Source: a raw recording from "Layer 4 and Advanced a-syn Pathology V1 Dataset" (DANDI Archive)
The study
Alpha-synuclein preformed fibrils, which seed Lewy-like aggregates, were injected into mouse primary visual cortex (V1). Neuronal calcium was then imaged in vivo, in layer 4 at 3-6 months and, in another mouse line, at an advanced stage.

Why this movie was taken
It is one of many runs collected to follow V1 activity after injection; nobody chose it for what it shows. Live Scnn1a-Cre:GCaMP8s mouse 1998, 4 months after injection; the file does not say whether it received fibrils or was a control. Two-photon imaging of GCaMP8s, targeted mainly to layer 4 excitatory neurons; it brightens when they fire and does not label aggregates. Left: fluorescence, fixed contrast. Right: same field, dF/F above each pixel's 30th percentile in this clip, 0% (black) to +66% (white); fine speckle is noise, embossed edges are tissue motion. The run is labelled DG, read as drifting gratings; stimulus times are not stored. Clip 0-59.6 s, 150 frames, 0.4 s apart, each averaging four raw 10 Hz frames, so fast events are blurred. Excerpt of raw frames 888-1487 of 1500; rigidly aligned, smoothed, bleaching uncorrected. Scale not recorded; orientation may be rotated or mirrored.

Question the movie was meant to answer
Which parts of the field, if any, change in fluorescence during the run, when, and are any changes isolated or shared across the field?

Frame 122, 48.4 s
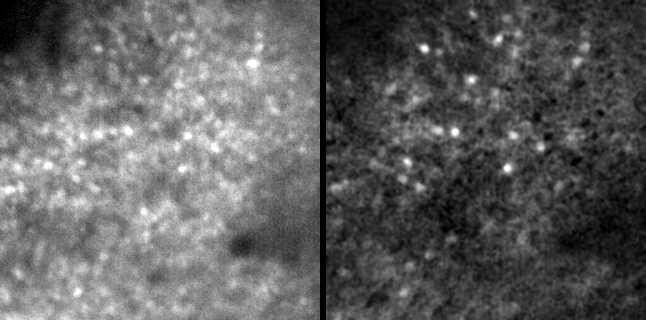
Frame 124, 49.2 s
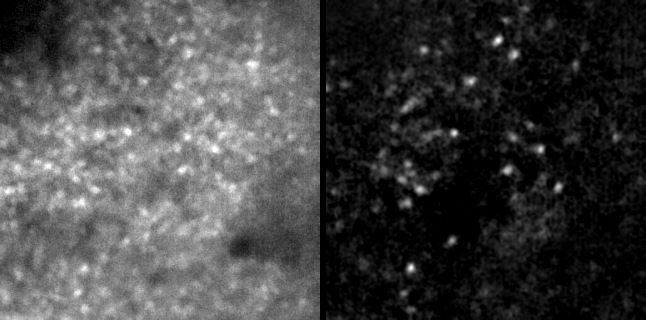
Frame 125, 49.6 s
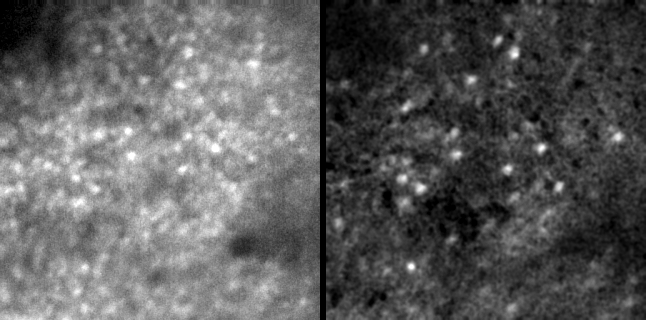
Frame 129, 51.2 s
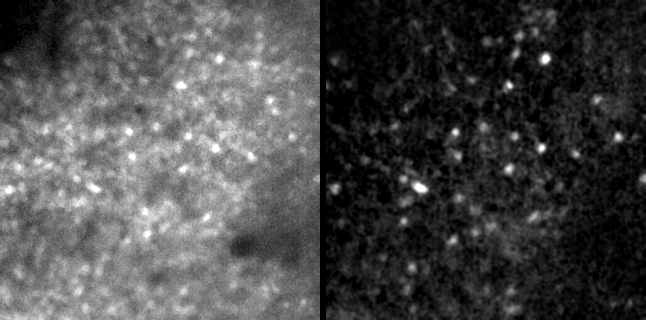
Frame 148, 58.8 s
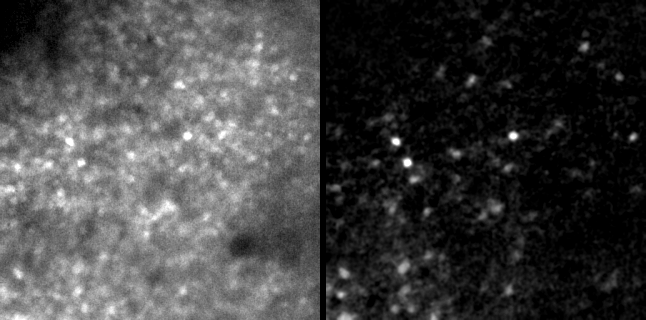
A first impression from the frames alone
The same widely spaced cells are co-active at 47.6 s and again at 58.8 s. The dF/F frames at 47.6 and 58.8 s show compact spots at matching positions for all four cells. The left-hand and right-of-centre cells are among the brightest both times. The notes called the final set new, so they missed this recurrence. The members lie far apart and many cells between them stay dark. The summary places the tissue-structure change at 48.4-51.6 s, so both moments lie outside it and a displaced focal plane explains this repeat less well than the 38/49 s repeat. A repeated grating direction or a recurrently connected ensemble could do this; both are inference. Only sampled frames were compared, so chance overlap has not been tested.

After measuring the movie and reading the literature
Four scattered V1 cells light up together twice
In a one-minute recording of mouse visual cortex, four widely spaced cells brightened together twice, about 11 seconds apart, and at no other time; a repeated moving-stripe stimulus is the likeliest but untested reason, and the rest of the cell population repeated only weakly at that moment.

Not testable here: whether the same grating was shown at the two moments, since no stimulus log exists. And one test went against a wider reading: the population as a whole does not clearly repeat at this pair.

Seen. Four separated cells in layer 4 targeted cortex brighten together at 47.6 s and 58.8 s. Each rises by 0.37-0.67 above its baseline after local neuropil is removed, and the four exceed 0.15 together at no other time. The upper-right cell gives a brief transient both times; the left cell turns on near 45 s and is still up at 47.6 s. These look like calcium events, not speckle. Two further cells, at (86,309) and (71,141), are active both times, the second marginally.

How special is it? Nine of 286 cells are active in the first window and nineteen in the second, with four shared. Uniform chance would seldom give this (p=0.0014), but shuffles that keep the busy last 25 s often do (p=0.12). In fixed windows the pair's population correlation is 0.08 (p=0.31) and vanishes without the recurring cells. Corrected for tissue structure it ranks 60 of 903 late pairs. The whole-clip search-wide shuffle is kinder (p=0.014). I therefore keep the claim to these few cells.

The context is suggestive. Around the same lag, 38 and 50 s share twelve cells and 43 and 56 s are also alike. Field-wide fluorescence pulses every 4.0-4.1 s in six of six movies, weakest in this one (p=0.039). The two moments lie on pulses three cycles apart, and the matching order of three windows is the best of six (p=0.013), although only one of three matched pairs is clearly positive. Ordered repeats beat a liberal null in all six movies at differing lags, as varied stimulus orders might give. I infer a grating cadence and a repeated direction. Onset intervals of 10.3-13.5 s fit an exact repeat poorly.

Tissue state is not independent: 58.8 s is the closest distant structural match to 47.6 s, contrary to the first reader's reassurance. Early frames with similar, though poorer, structure show the cells dark, and structure predicts 0.02-0.16 against 0.27-0.66 observed. Unique late axial focus, arousal, a spontaneous ensemble and coincidence remain open.

Recurring coactive groups in mouse V1 are established (PMC8376248), and layer 4 cells respond well to gratings (PMC7092962). Nothing here bears on synuclein, as the mouse's treatment is unknown. The sighting is sound; its cause is undecided and most likely ordinary.

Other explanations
1. Coincidence of busy cells in the active last 25 s: about 18%. For: p=0.12 and p=0.31 in activity-preserving nulls. Against: the four together exceed 0.15 at no other time, but the four were chosen because they matched.

2. Arousal or locomotion bouts: about 13%. For: activity rises after 35 s; structure in inactive pixels covaries with activity (r=0.69 over pairs). Against: different cells in successive epochs. No behaviour record, so untested.

3. Spontaneous or recurrently connected ensemble: about 12%. For: jittered intervals, partial membership. Not separable without stimulus log.

4. Focus or tissue displacement: about 7%. For: frame 148 is the best distant structural match to 120, and structural similarity itself peaks at lag 12 s in the late pairs (0.108). Against: ten early frames best matched in structure have core-cell dF/F averaging 0.00-0.05, max 0.15, but their match (<=0.13) is poorer than 120 to 148 (0.22); structure components trained before 36 s predict 0.02-0.16 against 0.27-0.66 observed, weakest for B (0.12, 0.16 of 0.29, 0.32). Displacement predicts 0.01-0.05. A unique late axial position cannot be tested: no z-stack.

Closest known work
Nearest opened: PMC8376248 (opened in part), Long-term stability of cortical ensembles. Same: frame-vector similarity shows recurring coactive groups in mouse V1 during drifting gratings and spontaneously. Differs: layer 2/3, one grating direction, many repeats, weeks. What is left as new: only the instance, four layer 4 cells in one fibril-study movie; no new principle.

PMC7092962 (opened in part): about 90% of layer 4 V1 cells respond to gratings, preferred dF/F 28.9%; same stimulus class and layer, no pathology or recurrence test.

PMC8643497 (opened in part): PFF-seeded mice, S1, stronger whisking-linked activity and correlation; other area, no gratings.

PMC7018721, PMC4974656 (abstracts only): sparse reliable V1 sets for natural images; scattered tuning with weak clustering. PMC6971207 (abstract only): layer 4 imaging under repeated gratings, about plasticity.

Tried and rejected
My earlier claim of a whole-population three-state sequence repeating in order is narrowed: in fixed 4 s windows only 1 of 3 matched pairs is clearly positive. Exact 11.2 s lag: 0.03 in the main movie, about zero elsewhere; the late-half stripe is broad, centred near 12-13 s, and absent in the first half, which instead peaks near 20 s. A ~20 s lag peak is seen in all movies but mostly near the segment edge; not used. The lag z-scores of a check use an approximate null. First look-elsewhere null was invalid, because circular shifts make first and last frames neighbours; redone in a check. Additive screen light as source of the 4 s rhythm: in the main movie amplitude scales with brightness (3.75 dark, 24.8 bright; 0.024 relative in both), so uniform leak is unlikely; equal relative size also fits a common multiplicative change or scattered light, not excluded.

Processing: averaging four 10 Hz frames blurs timing to 0.4 s and can merge events up to that apart, so 'together' means within a frame or two, but cannot copy a spot to a time 11 s later. The right panel's 30th-percentile baseline favours late-active cells, yet the left-panel neuropil-subtracted traces show the same events. The 60 s excerpt of a 150 s run limits the count to two occurrences and ends during the second. Rigid alignment cannot correct axial or local motion. Two-photon imaging of one plane is not a projection.

